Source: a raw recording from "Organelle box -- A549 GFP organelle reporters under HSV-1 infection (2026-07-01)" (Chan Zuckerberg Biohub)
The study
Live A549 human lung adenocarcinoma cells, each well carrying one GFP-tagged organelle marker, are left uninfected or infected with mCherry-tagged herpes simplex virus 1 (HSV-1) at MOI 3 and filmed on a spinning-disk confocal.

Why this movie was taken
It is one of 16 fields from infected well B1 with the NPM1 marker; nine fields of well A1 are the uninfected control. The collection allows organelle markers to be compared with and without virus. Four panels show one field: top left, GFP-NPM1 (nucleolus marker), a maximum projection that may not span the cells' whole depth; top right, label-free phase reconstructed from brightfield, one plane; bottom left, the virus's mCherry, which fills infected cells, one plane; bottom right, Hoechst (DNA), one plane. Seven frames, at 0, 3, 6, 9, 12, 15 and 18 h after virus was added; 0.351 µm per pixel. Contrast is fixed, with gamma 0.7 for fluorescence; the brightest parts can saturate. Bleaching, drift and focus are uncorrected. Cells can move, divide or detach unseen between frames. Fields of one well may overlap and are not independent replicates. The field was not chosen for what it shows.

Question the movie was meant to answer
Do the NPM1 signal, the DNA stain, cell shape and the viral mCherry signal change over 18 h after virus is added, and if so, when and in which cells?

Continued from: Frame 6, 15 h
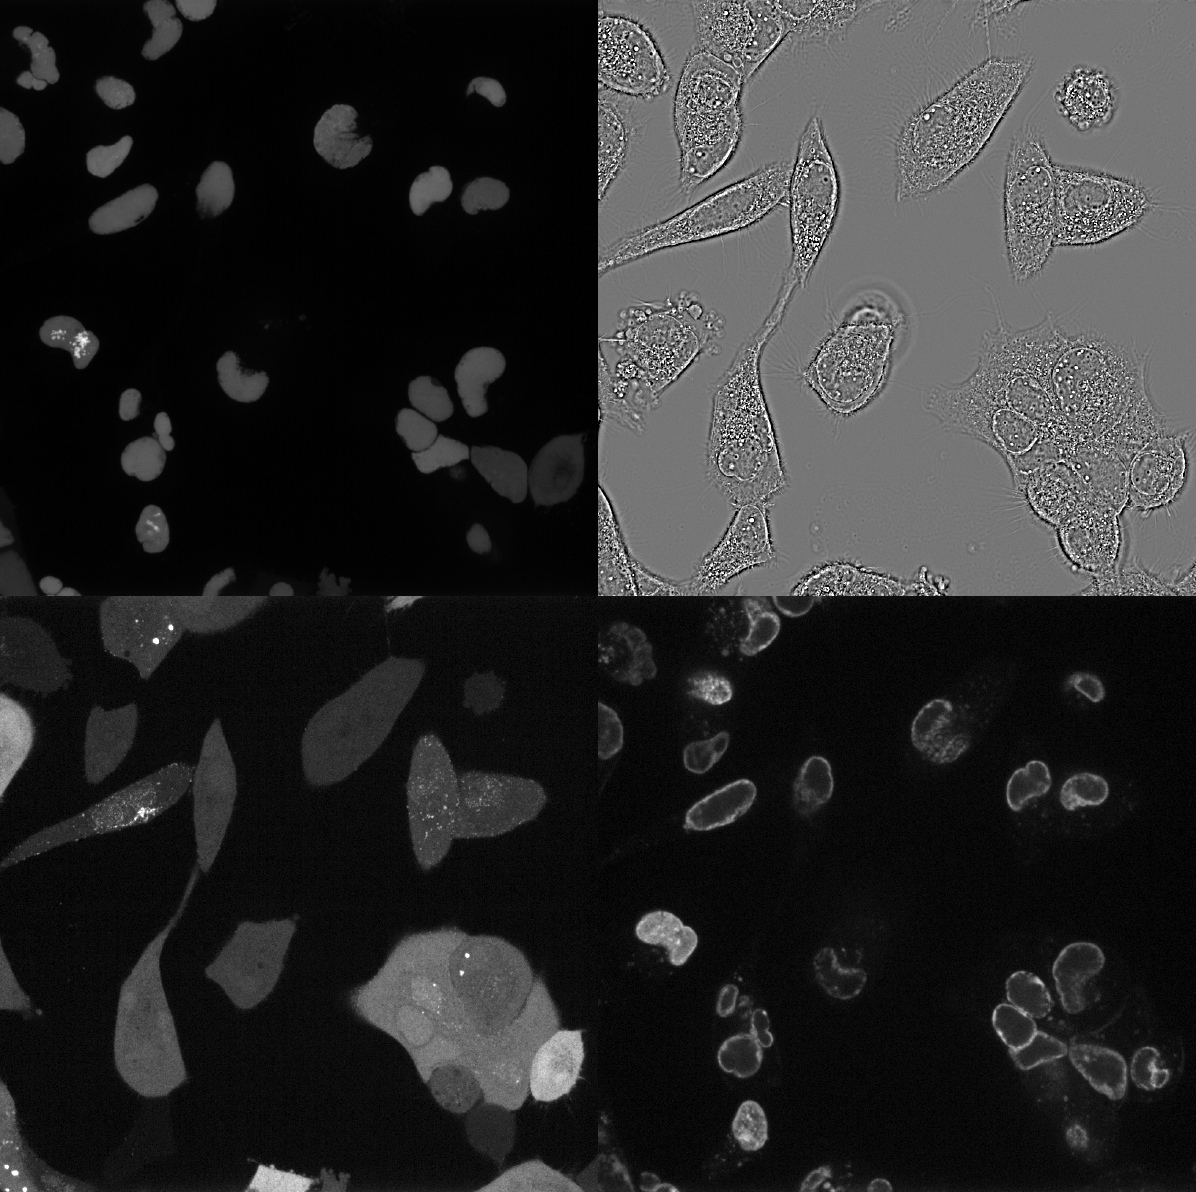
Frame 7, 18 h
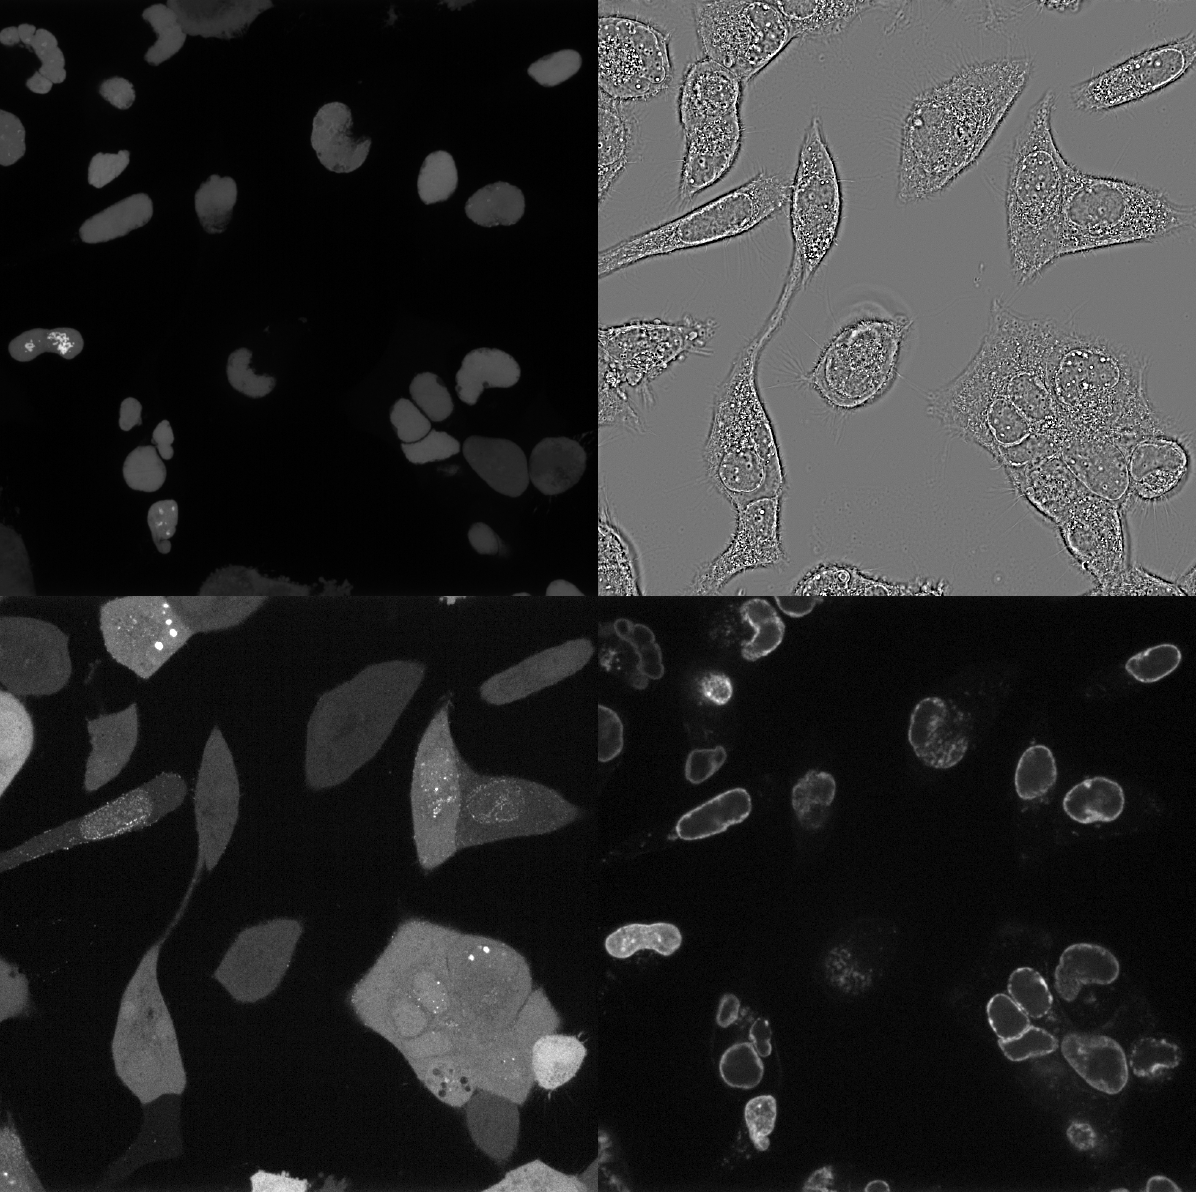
Most virus-infected cells are still attached and accumulating reporter at 18 h, so most are probably alive. In the cluster, the cell with the kidney-shaped nucleus and the lower rounded cell, both dim at 15 h, now nearly match their neighbours in mCherry. NPM1 shows whether they mix: faint GFP has leaked into the cytoplasm of the large evenly bright mass, on both sides of the kidney-nucleus cell, but that cell's own cytoplasm stays dark. It has therefore probably caught up independently, whereas the mass around it behaves as one connected cytoplasm. The brightest cell remains distinct, and the dark vacuole-like holes in the lower rounded cell have enlarged.

The pair right of centre has rounder, larger nuclei with continuous Hoechst rims and nearly even NPM1, consistent with expanding replication compartments. mCherry puncta outline and cross one of these nuclei, and in the upper-left elongated cell mCherry is now clearly stronger over the nucleus than in the cytoplasm, so reporter or labelled viral material gathers there. The blebbed cell above the pair has apparently re-spread, again showing that rounding is reversible.

The small cell attached below the lower-left infected cell has gained faint mCherry while its nucleus keeps nucleolar NPM1, so early nucleolar loss is not required for reporter expression. The left-hand cell still has nucleoli without mCherry. GFP also fills cells at the top and bottom edges, suggesting further nuclear leakage.

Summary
NPM1 normally concentrates in nucleoli and exchanges with a nucleoplasmic pool. At 0 h these A549 cells had clear nucleoli and no detectable mCherry. By 3 h several nuclei had spread their NPM1 nearly evenly, and by 6 h many cells had retracted or rounded. mCherry first stood out in one rounded cell at 6 h, alongside a Hoechst rim around a dark nuclear interior. The reporter reached about half of nuclei by 9 h, three quarters by 12 h and nearly all by 15–18 h, when most cells combined mCherry, even NPM1 and rimmed DNA. HSV-1 replication compartments pushing chromatin outward would produce this pattern, as in other cell types [PMC6832731], but no marker here shows those compartments directly.

NPM1 filled a few whole cells from 12 h, suggesting leaky nuclei. One of these disappeared by 15 h, through lysis or by lifting out of the imaged depth. Several rounded or blebbing cells re-spread by 15–18 h, and most cells stayed attached. The left-hand cell kept nucleoli and bright Hoechst without mCherry.

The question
All four readouts change. NPM1 redistributes from 3 h, shape changes are widespread by 6 h, mCherry spreads from 6 to 9 h, and DNA rims are distinct at 6 h and common from 9–12 h. Three fields of uninfected well A1 do none of this: nucleolar NPM1 stays about fourfold above the rest of the nucleus to 18 h, against a fall here from 4.5-fold to 1.2-fold, and mCherry stays at background. Their cells spread to cover over 95% of the area, while cover here falls from about 80% to below 60%. Their nuclei rise from 21–24 to 35–43 per field, while numbers here stay near 25–30. A second infected field repeats the changes, so Hoechst or imaging alone does not explain them. With one well per condition, well-to-well differences remain uncontrolled.

NPM1 dispersal often preceded mCherry: all six even nuclei at 6 h lacked clear mCherry. The link is not strict. At 18 h a small lower-left cell has faint mCherry with nucleolar NPM1, a small upper-left cell has mostly dispersed NPM1 without clear mCherry, and the budded upper cell changed both between 12 and 15 h. Three-hour gaps blur order and cell identity.

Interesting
1. Some infected nuclei become kidney-shaped. By 15–18 h the upper large and central nuclei have NPM1-free notches, with Hoechst puncta at or beside them. Clearly indented or lobed nuclei rise from about one in six to nearly half here, and similarly in a second infected field, but not in uninfected fields. An enlarged juxtanuclear compartment, perhaps Golgi, endosomes or viral assembly membranes, may indent the nucleus. The notches are fairly sure, the cause is a guess. Lamin, Golgi and lysosome markers in z-stacks, with microtubule disruption, would test it.

2. The right-hand cluster shares nearly even mCherry across several nuclei from 9 h, including one still nucleolated then. At 18 h leaked NPM1 fills the same mass but not the kidney-nucleus cell it surrounds, whose mCherry nearly matches. Partial virus-driven fusion that leaves this cell out is likely; overlap and simultaneous infection compete less well. Membrane labelling, photobleaching of one region, or a glycoprotein B-null virus would decide.

3. mCherry puncta gather over or around nuclei, in the upper-left elongated cell from 9 h and the right-of-centre pair by 12–18 h, and in the elongated cell the nucleus becomes clearly brighter than the cytoplasm by 18 h. They could be capsids, viral assemblies or reporter in vesicles. The localisation is fairly sure, the identity is not. Capsid and lysosome staining, or an encapsidation-blocking drug, would distinguish these.

